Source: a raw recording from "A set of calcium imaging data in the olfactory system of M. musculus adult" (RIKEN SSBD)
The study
In vivo two-photon GCaMP imaging (Olympus FV1000) in adult mice, covering olfactory sensory neuron cell bodies, their axon terminals in olfactory bulb glomeruli, and mitral/tufted cell dendrites and cell bodies. The collection was made to compare activity during nasal airflow (natural breathing, artificial sniffing or continuous flow) and during odors at several dilutions.

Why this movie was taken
It is trial 3 at airflow rate 200 (probably mL/min) in field "anterior1", one of repeated trials at rates 100, 200 and 300. It shows mitral/tufted cell dendrites in glomeruli; the GCaMP variant and genotype are not recorded. Both panels show the same 509 x 509 µm field (1.99 µm per pixel). Left: fluorescence in gray, fixed contrast. Right: dF/F against the mean of 0-9 s, blurred by 4 µm; black no change, red +30%, yellow +80%, white +150% or more, blue -25%, cyan -50%. There are 104 frames, 0.429 s apart, from 0.0 to 44.2 s, each a 3-frame running mean. Airflow times are not recorded; onset near 13 s is only inferred from sampled trials of the series, and the end is unknown. There is no motion or bleaching correction, and the scan is too slow to resolve sniffs.

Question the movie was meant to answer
Does fluorescence in the mitral/tufted cell dendrites change during nasal airflow at this rate, and if so where, when and in which direction?

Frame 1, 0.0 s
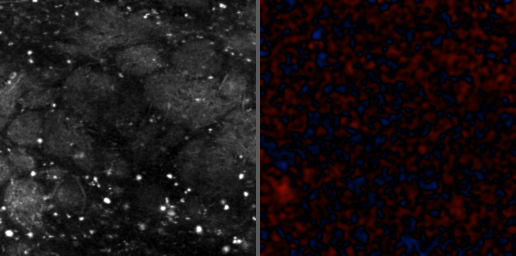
The mitral and tufted cells are at rest, before the presumed airflow onset. Their apical dendrites branch into tufts that fill the glomeruli, seen here as rounded, faintly fluorescent territories, some with a fine fibrous texture, separated by darker borders where juxtaglomerular cells and their processes probably lie. Each glomerulus normally collects axons from sensory neurons expressing the same odorant receptor. Their glutamate depolarizes the tufts, and calcium enters through synaptic receptors and voltage-gated channels, brightening GCaMP. Periglomerular and short-axon cells can inhibit both axon terminals and tufts, so a stimulus may raise calcium in one glomerulus and lower it in another.

Other work shows that many olfactory sensory neurons also respond to mechanical pressure, so airflow without added odor may drive this circuit. The trial asks which glomeruli it excites or suppresses.

For now, dF/F is a weak mottle of small rises and falls that mostly ignores glomerular outlines, as expected from noise around the baseline. One exception is a modest rise over the brightest glomerulus, possibly spontaneous or breathing-related input, though one frame cannot establish that. Resting brightness differs between glomeruli, probably reflecting indicator level, tuft density and depth as well as resting calcium, so it does not rank their activity.

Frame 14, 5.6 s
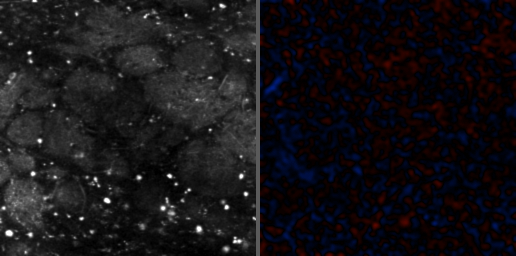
The tufts fluctuate on their own before the presumed airflow onset, and they do so glomerulus by glomerulus. The small glomerulus beside the brightest one rises as a compact unit at 1.7 and 2.6 s, is back near its mean by 3.9 s and sits slightly below it at 4.7 s. A change that fills one glomerulus suggests that the tufts sharing it were depolarized together, probably by a burst of breathing-driven or spontaneous sensory input, amplified by glutamate spillover and gap junctions between sister mitral cells. The next glomerulus dips weakly at 1.7 s, but that is too slight to claim lateral inhibition. The later dips may partly reflect a baseline mean that includes the rise itself.

The early rise over the brightest glomerulus was gone by 0.9 s, so it was brief too. A thin process at the field's edge swings from above to below its mean, which could be dendritic calcium or slight tissue movement. Any airflow response must outlast or exceed these fluctuations.

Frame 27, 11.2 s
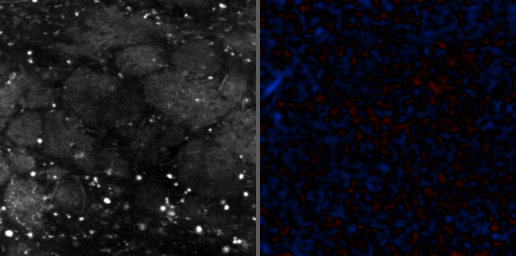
The tufts keep firing spontaneous glomerular events before the presumed airflow onset, and neighboring glomeruli take turns. The round glomerulus next to the small one from the earlier events rises slightly, by about 5%, from 7.3 to 8.6 s, while the small one sits slightly below its mean for much of that time. The small one then brightens as a compact unit, to about +20% at 9.4 s and just over +25% at 9.9 s, is already fading at 10.3 s and is back near its mean by 10.7 s. A faint adjacent territory rises weakly from 8.6 to 10.3 s.

Separate timing suggests that each glomerulus receives its own input bursts, rather than a shared breathing drive lifting them all. The small glomerulus could be dipping through lateral inhibition while its neighbor is active, but its baseline mean includes its earlier rise, so the dip remains weak evidence.

At 11.2 s much of the field is marginally dimmer and the edge process is low again, probably from slight focus drift or bleaching. A single-glomerulus rise of about 25% lasting a second or so therefore cannot by itself be credited to airflow.

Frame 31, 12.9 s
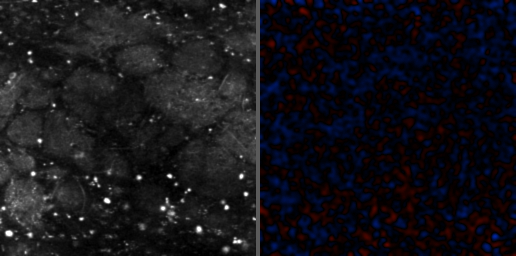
The tufts are quiet just before the presumed airflow onset. From 11.2 to 12.9 s no glomerulus rises or falls as a compact unit, and the small and round glomeruli that took turns earlier both stay near their means. Their bursts are therefore intermittent, with pauses of at least a couple of seconds, which fits irregular spontaneous or breathing-related input better than steady drive.

A faint dimming spreads over several glomeruli and the borders between them in one part of the field, while scattered weak rises appear elsewhere. Because this pattern ignores glomerular outlines, slight tissue drift is likelier than inhibition of particular tufts. The edge process stays low until 12.4 s and is nearly back to its mean by 12.9 s. This brief, reversible dip argues against bleaching there and favors movement, although a calcium change in the process remains possible.

No airflow response is detectable yet, so the tufts would enter any stimulus from a near-baseline state.

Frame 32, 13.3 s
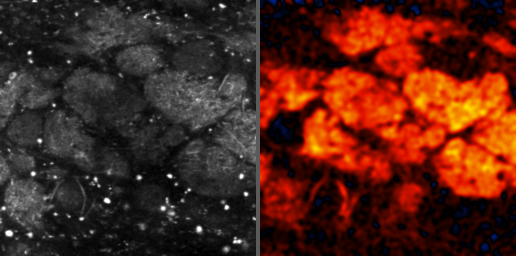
The mitral and tufted cells are abruptly excited across most of the field, as expected if airflow has started. Within one frame their tufts go from near baseline to roughly +30 to +50%, strongest in the large glomerulus and its neighbors, where patches reach about +65%. The spontaneous events reached only about +25%, one glomerulus at a time. Because each frame averages three, the underlying jump is probably about three times larger and sharper.

Calcium rises within glomerular outlines while borders stay dark and bright puncta stay put, which argues against tissue movement. Many sensory neuron populations probably fired together and released glutamate onto the tufts. Mechanical stimulation could do this, but so could trace odorants in the air. In other rodent work, airflow drove mitral cell dendrites in more glomeruli than it drove sensory axons [PMC13116878], so circuitry beyond the axon terminals may widen the response.

The response is selective: two rounded glomeruli beside strong responders stay near their means, the small, spontaneously active one has not yet joined, and the brightest rises only weakly. Their receptor inputs may be less airflow-sensitive or slower, or local inhibition may hold them down. Thin curved processes flanking another quiet glomerulus also brighten, probably dendrites supplying active tufts elsewhere.

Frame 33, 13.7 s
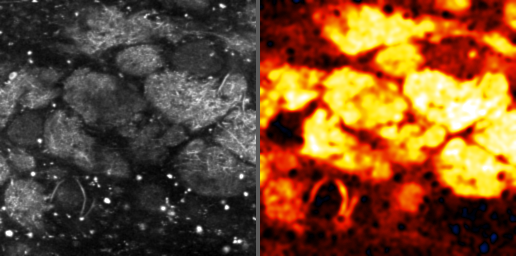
The excited tufts keep gaining calcium, roughly doubling their rise in one frame: most responding glomeruli now stand at about +80 to +120%, and parts of the large one approach +150%. The three-frame averaging would turn even an abrupt step into such a ramp, so it need not mean slow recruitment.

The ranking of glomeruli and the hottest patches inside the large one are unchanged, so the same tufts are being driven harder. Patches within a glomerulus could reflect dendrites with different input or indicator content.

Selectivity holds. One rounded glomerulus stays near or slightly below its mean, and the brightest reaches only about +40%. The other rounded quiet one rises weakly, much like the borders, probably from scattered or out-of-focus light, although a spot within it brightens strongly, perhaps a passing dendrite. The curved processes also brighten around a nearly silent core, supporting the idea that they belong to cells active elsewhere.

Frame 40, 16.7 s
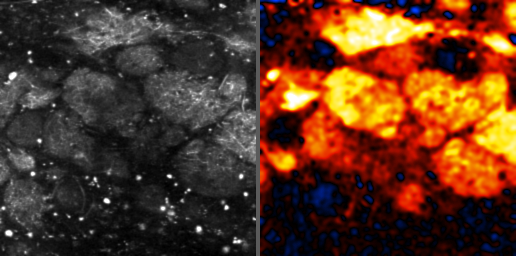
The mitral and tufted cells pass their shared peak at about 14.2 to 14.6 s, then separate by glomerulus, so the airflow-like response has a transient and a sustained part. The uppermost and wedge-shaped glomeruli peak last among the large responses, near +190 to +200% judging from raw fluorescence, and are still at about +105 to +130% at 16.7 s. The central pair and the large glomerulus below it have fallen to about +50 to +65%, and others to +30 to +40%. The brightest one is back near its mean by about 16 s. The indicator is shared, so these differences probably reflect receptor adaptation, presynaptic inhibition or local inhibition of tufts.

The small, spontaneously active glomerulus starts one frame after the others and holds about +100% from 14.6 to 15.4 s, suggesting slower input or delayed disinhibition.

The glomerulus enclosed by the curved processes falls below its mean from about 15 s, as a compact unit, but only to about -6%. This is small yet well outside its resting fluctuations, and the same core dips in other trials. Short-axon and periglomerular cells could cause it, but loss of sensory glutamate is at least as likely: in other work, suppressed mitral/tufted calcium nearly always accompanied reduced glutamate input [PMC8059884]. The processes have nearly faded by 15.9 s, confirming activity distinct from their core.

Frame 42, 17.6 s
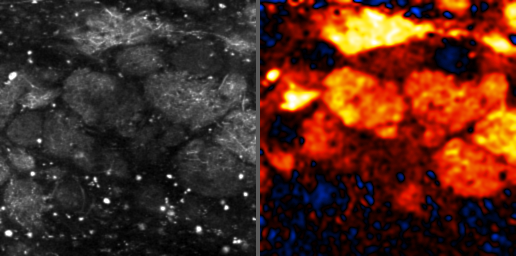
The mitral and tufted cells keep separating by glomerulus, with several losing calcium together while others hold. In under a second the two large central glomeruli fall from about +60 to +65% to roughly +40 to +45%, the round one below the uppermost halves to about +15%, and the small, spontaneously active one drops from about +65% to under +40%. The uppermost glomerulus stays near +100% and the small wedge-shaped one at the side of the field above it, while the large one below the central pair changes little. Such uneven decline suggests differing input, adaptation or inhibition; indicator decay after a common shutoff would need unequal residual calcium, so the end of airflow cannot be read from it.

The quiet rounded glomerulus among these responders now sits just below its mean, by about 3%. Fading scattered light from its neighbors could be unmasking this as easily as inhibition could be creating it, so suppression here is only suggested. The core enclosed by the curved processes remains clearer, at about -6%.

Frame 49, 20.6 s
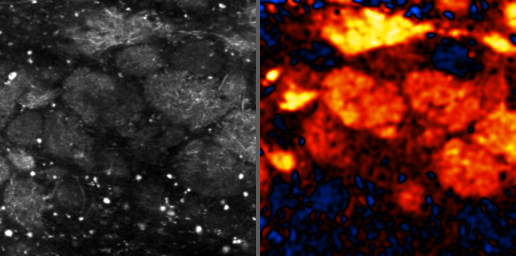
The mitral and tufted cells remain driven more than 7 s after the onset, and calcium rises again in one glomerulus after another. The uppermost regains a little by 18.4 s, the central pair climbs from about +35 to +42% to +45 to +53% near 19.3 s, and the large one below it and the small, spontaneously active one crest about 20.2 s, the small one recovering from about +25% to +70%. Indicator decay cannot produce new rises, so these tufts still receive excitation.

The order, however, follows the sequence in which the laser scans the field: glomeruli on the same rows rise together whatever their distance apart. The tufts are therefore probably following a rhythmic drive near 2 Hz, such as sniff-like pulses, which the slow scan turns into a false slow ripple. It is not good evidence for glomeruli being re-excited separately or for waxing and waning inhibition. The small glomerulus's larger swing may include its own bursts.

Beneath this ripple the uppermost and wedge-shaped glomeruli decline to about +80 to +90%, consistent with receptor adaptation or growing presynaptic inhibition. The core enclosed by the curved processes stays about 7% below its mean, and the quiet rounded one about 4%. The brightest glomerulus dips by up to about 5% too, so drift or bleaching could contribute to such small falls.

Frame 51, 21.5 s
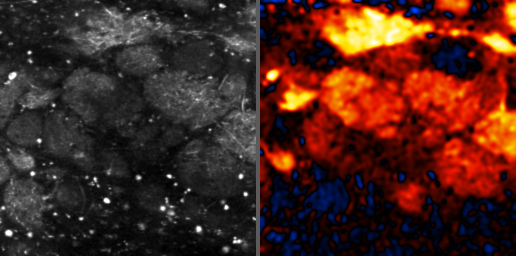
The mitral and tufted cells stay driven about 8 s after the presumed onset, with calcium rising in glomeruli scanned early in each frame while it falls in those scanned late. The uppermost glomerulus regains calcium from about +80% to +95%, and the round one below it from about +12% to +20%. The large one below the central pair slips from about +35% to nearer +25%, and the small, spontaneously active one eases from about +67% to +50%. The central pair, lying between, barely changes.

These opposite changes fit the next turn of the scan-ordered ripple seen from 18 s, so they probably share one fast rhythmic sensory drive and need not mean that glomeruli are being excited and inhibited in opposition. They do argue against a shutoff of airflow.

The core enclosed by the curved processes stays about 7% below its mean and the quiet rounded glomerulus about 4%, so their small deficits are sustained.

A thin process beside the strongly active glomerulus at the field's edge brightens modestly, possibly a dendrite of those tufts, though slight movement could also explain it.

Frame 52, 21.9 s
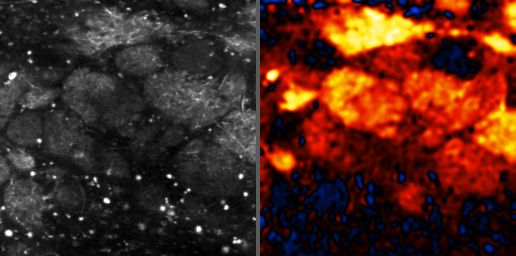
The tufts of the two large central glomeruli gain calcium again about 8.6 s after the presumed onset. The left one rises from about +35% to +44% and the right one from about +31% to +36%, with hot patches near +65% in the left. The strongly active glomerulus at the field's edge gains with them. The gain fills each glomerulus while the border between them stays dark, so it belongs to the tufts rather than to scattered light.

This comes about 3 s after the pair's last crest, while the uppermost glomerulus, scanned earlier, has already begun to fall and the large one below the pair, scanned later, has not yet turned up. That sequence again fits fast rhythmic input seen through a slow scan better than a fresh burst selecting these glomeruli. It does show that the sensory drive, probably pulsed airflow, is still present.

The two glomeruli below their means change by only a percent or two, so this added activity does not visibly deepen their dips.

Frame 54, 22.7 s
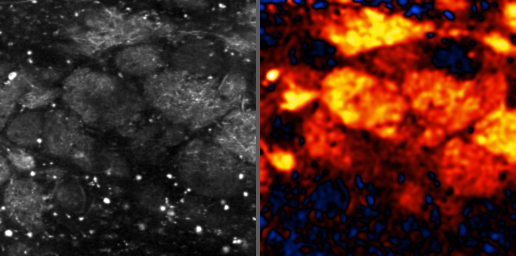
The tufts of the large glomerulus below the central pair now regain calcium, up to about 0.8 s after the pair's own rise. They climb from about +22% to nearly +30%, and the gain fills the glomerulus. The small, spontaneously active glomerulus, on similar scan rows, climbs more, from about +57% to +74%, and the left central one reaches about +50%.

The uppermost glomerulus meanwhile loses calcium, from about +90% to +67%, together with its neighbor on the same rows. Rises low in the scan with falls high in it complete a second turn of the ripple, about 3 s after the first. The delay between glomeruli is therefore probably set by when each row is scanned within a cycle of about half a second, rather than by inputs arriving nearly a second apart. The tufts still appear to receive rhythmic sensory drive, with no sign of an airflow shutoff.

The core enclosed by the curved processes remains about 4% below its mean and the quiet rounded glomerulus about 2%.

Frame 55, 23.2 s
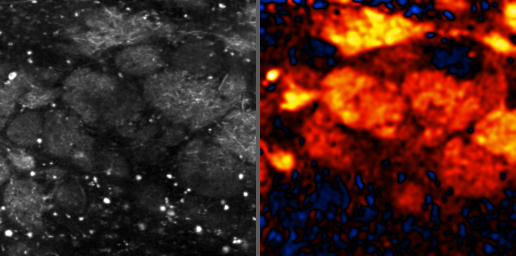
The mitral and tufted cells lose calcium together in most glomeruli, ending the brief gain that began at 21.9 s. In one frame the tufts of the left central glomerulus fall from about +50% to nearer +38%, and the right central one from about +40% to +32%. The strongly active one at the field's edge, the small, spontaneously active one and, less, the wedge-shaped one weaken too. Their internal hot patches persist at lower intensity, so the same tufts remain active with less calcium.

The step differs from the scan-ordered ripple. The small glomerulus and the large one below the pair fall near the moment of their expected crest, while the uppermost, due to recover, slips slightly. This loss is therefore more likely a weakening of the shared sensory drive, possibly the end of airflow, though one step is not decisive and the responders remain well above baseline.

The quiet rounded glomerulus and the core enclosed by the curved processes stay about 3 to 4% below their means. The dip around the quiet one reaches slightly farther, but less scattered light from fading neighbors could explain that as well as inhibition.

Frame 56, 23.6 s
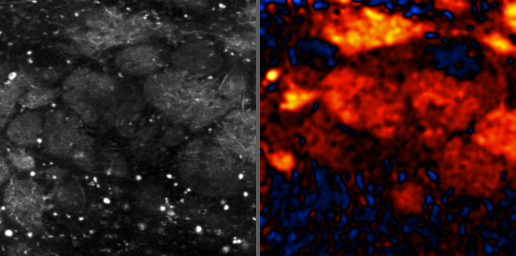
The mitral and tufted cells are now losing calcium in nearly every responding glomerulus, extending the decline that began at 23.2 s. Tufts of the central pair drop from about +32 to +38% to about +20%, the large glomerulus below them falls to about +15%, and the one at the field's edge weakens from +50% to about +32%. The uppermost glomerulus, which hardly weakened in the previous step, falls from about +64% to +48%, and the small, spontaneously active one to about +44%.

A fall shared by all scan rows, about 10 s after onset, makes an end or drop in airflow more plausible than the earlier ripple did. With less glutamate arriving, tufts would clear calcium while GCaMP fluorescence decays. A shared pause in sensory input or wider inhibition remains possible, since the responders are still above baseline. One weakly active glomerulus away from the main group holds near +20%, and the round one that stayed quiet through the response begins to rise, to about +7%, which argues against uniform dimming.

The quiet rounded glomerulus and the enclosed core stay about 4% below their means, so their dips have not yet lifted along with the excitation.

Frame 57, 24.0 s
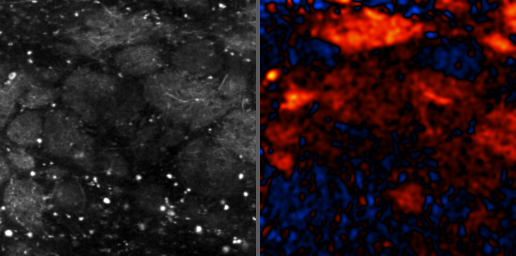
The mitral and tufted cells keep losing calcium, and the central pair loses half or more of its remaining signal in one frame. Those tufts fall from about +20% to about +8 to +10%, the large glomerulus below them approaches its mean, and the uppermost, edge and small, spontaneously active glomeruli also drop. Successive broad steps of similar size are what three-frame averaging would make of a rapid loss of drive near 23 s. The same collapse falls at the same time in other trials of this field, so airflow probably ended or weakened, leaving less sensory glutamate.

Not all cells follow. In the right central glomerulus a thin curved process stays near +40% and stands out as its surroundings fade, probably a dendrite retaining calcium or still driven, though a slight focus shift could sharpen it. The weakly active glomerulus away from the main group holds near +15%, and the round, spontaneously active one climbs to about +11%, perhaps from its own input or from release of inhibition.

The quiet rounded glomerulus remains about 5% low, and the enclosed core about 3%. Faint dips also spread into borders, where drift or fading scattered light is likelier than inhibition.

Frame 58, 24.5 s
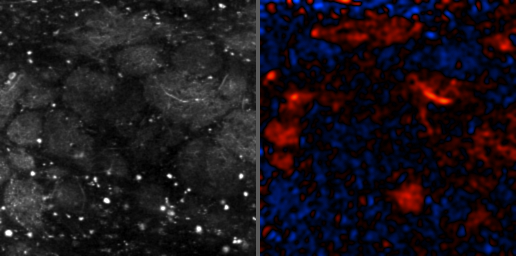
The mitral and tufted cells have now lost most of the shared excitation: tufts of the central pair are near baseline, and the uppermost glomerulus falls from about +30% to +8%. The wedge-shaped one more than halves to about +16%, and the edge and small, spontaneously active ones weaken too. This further broad drop fits airflow having ended or weakened, with sensory glutamate withdrawn and calcium clearing.

Against that decline, the round, spontaneously active glomerulus, silent through the response, keeps its new rise at about +13%, with patches near +20%, and the weakly active one away from the main group strengthens to about +19%. These tufts probably receive independent input or are relieved from inhibition as their neighbors fall silent.

The curved process now stands out sharply with a branch, perhaps a dendrite still carrying calcium. Another fine process near the opposite edge also sharpens, however, so a slight focus shift is a stronger alternative. Weak dips across central glomeruli and borders could likewise reflect drift or bleaching. The quiet rounded glomerulus stays about 6% low, without rebound.

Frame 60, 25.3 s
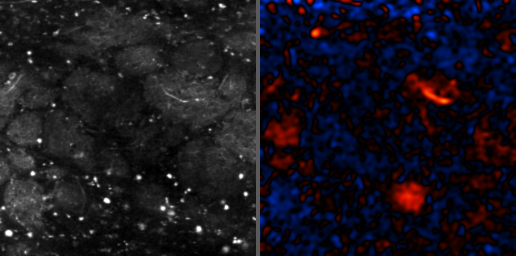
The mitral and tufted cells finish losing the shared excitation, with little left of the response about 12 s after onset. Tufts of the uppermost glomerulus reach their mean, mostly by 24.9 s, and the wedge-shaped one fades from about +16% to nearly nothing. The decline is slowing as little calcium remains, which fits withdrawn sensory drive followed by calcium clearance and indicator decay.

The round, spontaneously active glomerulus stays near +11%, and the weakly active one away from the main group climbs to about +24%. The small one nearly fades by 24.9 s, then edges up again. A rise after the drive is gone cannot be slow clearance, so the weakly active tufts probably receive separate input or have been released from inhibition.

The curved process keeps its signal, and a spot at the uppermost glomerulus's margin brightens as the tufts around it fade; slight focus drift could explain both. The core enclosed by the other curved processes is back at its mean, so its suppression has lifted with the excitation. The quiet rounded glomerulus is still about 6% low, no shallower than before, and a small dim territory at the uppermost glomerulus's margin is similarly low. Those dips are therefore not simply tied to their neighbors' activity, and drift or bleaching may contribute.

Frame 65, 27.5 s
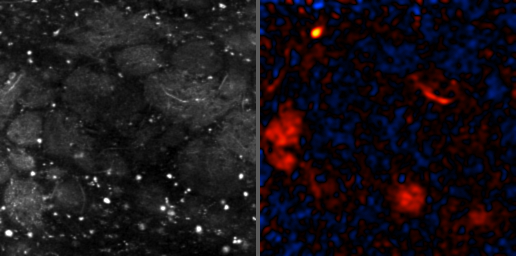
The mitral and tufted cells are back to activity confined to a few glomeruli, with no renewed shared response. Tufts of the small, spontaneously active glomerulus gain calcium from about +8% to +27% between 25.7 and 26.6 s and ease to about +20% by 27.5 s. The round one beside it climbs more gradually, from about +11% to +21%. Before onset these two took turns; now they overlap, and the round one has been up for over 3 s, longer than its earlier events. They probably receive separate sensory bursts, but release from inhibition after the airflow-like response could also prolong the activity.

Tufts of the central pair stay near baseline, so airflow has probably not resumed. The weakly active glomerulus away from the main group holds near +22 to +25%, and the dim territory at the uppermost glomerulus's margin recovers from its dip. A faint process beside the small glomerulus also brightens, perhaps a dendrite of its cells.

The spot at the uppermost glomerulus's margin reaches about +90% while the curved process fades. These opposite changes could reflect local calcium or tissue drift. Weak, patchy dips remain, without clear rebound.

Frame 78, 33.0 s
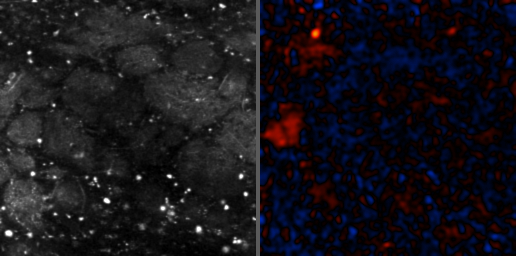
The mitral and tufted cells let their remaining local activity wind down, each glomerulus on its own schedule. Tufts of the round, spontaneously active glomerulus reach about +32% at 29.2 to 29.6 s, with patches near +40%, then decline slowly to about +14% by 33.0 s. A similar slow rise follows the collapse in other trials of this field, so it is probably linked to the end of the drive, through release from inhibition or delayed input, rather than a chance spontaneous event. The small one beside it drops to about +8% by 28.3 s, flickers up to +13% at 29.2 s and is slightly below its mean from about 30.5 s.

The weakly active glomerulus away from the main group holds near +17 to +20% until 30.5 s, then fades to near baseline. A plateau followed by late decay fits sustained input that stopped better than slow calcium clearance.

Central tufts stay near baseline, so no shared airflow-like response returns. The dim territory at the uppermost glomerulus's margin, low at the end of the shared response, rises to about +10% from 30.9 s while the main body of that glomerulus stays silent. The spot beside it stays bright until 32.2 s and then weakens, while the curved process nearly disappears; local calcium or tissue drift could explain either.

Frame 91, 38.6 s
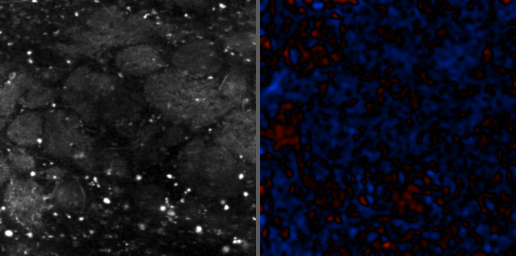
The mitral and tufted cells continue with isolated glomerular events about 15 s after the shared response collapsed, and these too are fading. Tufts of the round, spontaneously active glomerulus reverse their decline briefly, rising from about +14% to nearly +20% at 34.3 s. They drop to about +5% by 36.0 s and stay there, so a late burst probably interrupted the decay. The small one beside it dips only briefly, to about -8% at 33.9 s.

A dim glomerulus away from the main group, the weakly active one that had faded, rises again slightly as a unit, to roughly +7 to +10% from 34.3 to 36.0 s. Such a return supports intermittent sensory input over lingering calcium. Central tufts stay near baseline, so no shared response returns.

The core enclosed by the curved processes is no longer suppressed, although its weak patches are too small to call rebound. Faint dimming crosses glomeruli and borders by 37.8 s, while the marginal spot fades, returns and fades again; drift could explain both.

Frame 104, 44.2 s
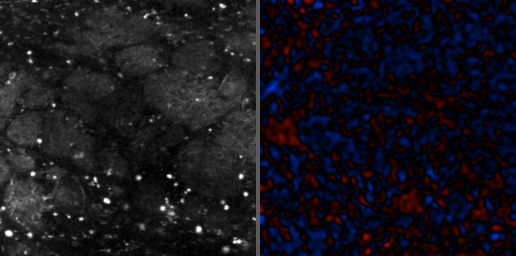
The mitral and tufted cells end the trial with brief activity in a few glomeruli and no second shared response. Tufts of the small, spontaneously active glomerulus jump to about +15% by 40.3 to 40.8 s and stay up at 41.2 s, then fall to about -10% at 42.5 to 43.3 s. That dip could be inhibition, but a baseline inflated by their early bursts may explain some of it. The round neighbor, the dim glomerulus away from the main group and a faint territory farther off also strengthen weakly around 40.3 to 41.2 s. This overlap weakens the earlier case against shared breathing drive, although the edge process recovers from its dip at the same time, so slight movement may contribute.

Central tufts stay near baseline and the glomeruli that dipped show no clear rebound. The trial thus contains one strong, reversible, glomerulus-selective excitation from about 13 to 25 s, with small dips of well under 10% in two glomeruli, only one of which clearly ends with the excitation. Airflow is its probable cause, but its timing is unrecorded.

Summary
Mitral and tufted cells extend apical dendritic tufts into glomeruli, where sensory axons release glutamate and local interneurons inhibit both sides; tuft calcium, read by GCaMP, reports the balance. Before 13 s, tufts were quiet except for events confined to single glomeruli, up to about +25%. At 13.3 s, most glomeruli brightened abruptly, by +30 to +50% in one averaged frame and +80 to +120% by 13.7 s, peaking at 14.2 to 14.6 s near or above +150%. A small one started one frame later and held about +100% until 15.4 s. They then diverged: the uppermost and wedge-shaped glomeruli stayed near +70 to +115%, while others settled at +20 to +60%. From about 18 to 23 s a ripple of roughly 3 s crossed the field in scan order, probably a rhythmic drive near 2 Hz sampled too slowly. One enclosed glomerulus fell to about -7% from 15 s and recovered by 25.3 s; another dipped to about -5% and stayed low afterwards. From 23.2 s the shared excitation collapsed, and it was gone by 25.3 s, probably because sensory drive was withdrawn. Afterwards a few glomeruli produced modest, local events, without a second shared response.

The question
The movie answers this largely. Dendritic fluorescence rises strongly in most glomeruli from 13.3 s (compare 0.0 with 13.7 s), remains selectively high at 21.9 s and is largely lost by 24.5 s. Decreases are weak, at most about -5 to -8%. The rise respects glomerular borders and far exceeds the earlier events, so movement cannot explain it. Two other trials at this rate, and one each at rates 100 and 300, start and collapse at the same times, so an imposed stimulus of about 10 s is the likely cause rather than spontaneous activity. Airflow times are still unrecorded, and trace odorants in the air are not excluded. Peaks are similar across rates, but the left central glomerulus at 18 s held about +13% at rate 100, +42 to +60% at 200 and +60% at 300. Single trials at 100 and 300 make that dependence on flow only a suggestion.

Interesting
1. The round, spontaneously active glomerulus stayed near its mean during the shared response (13.7, 21.9 s), began to rise at 23.6 to 24.0 s and reached about +32% at 29.2 s. It rises after the collapse in all four other trials opened, so a link to the end of the drive has moderate confidence; rebound from inhibition as the cause has low confidence. Align trials to recorded airflow offset, with and without GABA receptor block.

2. The glomerulus enclosed by active curved processes dipped while neighbors were excited and recovered after them. Confidence is moderate to high for this dip, low for the quiet rounded glomerulus, whose deficit outlasted the response. Lateral inhibition is possible, but in other work suppressed mitral/tufted calcium nearly always accompanied reduced glutamate input [PMC8059884]. Image sensory terminals or glutamate alongside tufts, silence short-axon or periglomerular cells, and correct motion.

3. Excitation lasted differently in each glomerulus. Receptor adaptation, presynaptic inhibition or sister-cell coupling could set these time courses; confidence is high that they differ, low about why. The later renewed gains are probably undersampled rhythmic input, with moderate confidence. Image faster, with respiration and flow recorded and receptors identified.

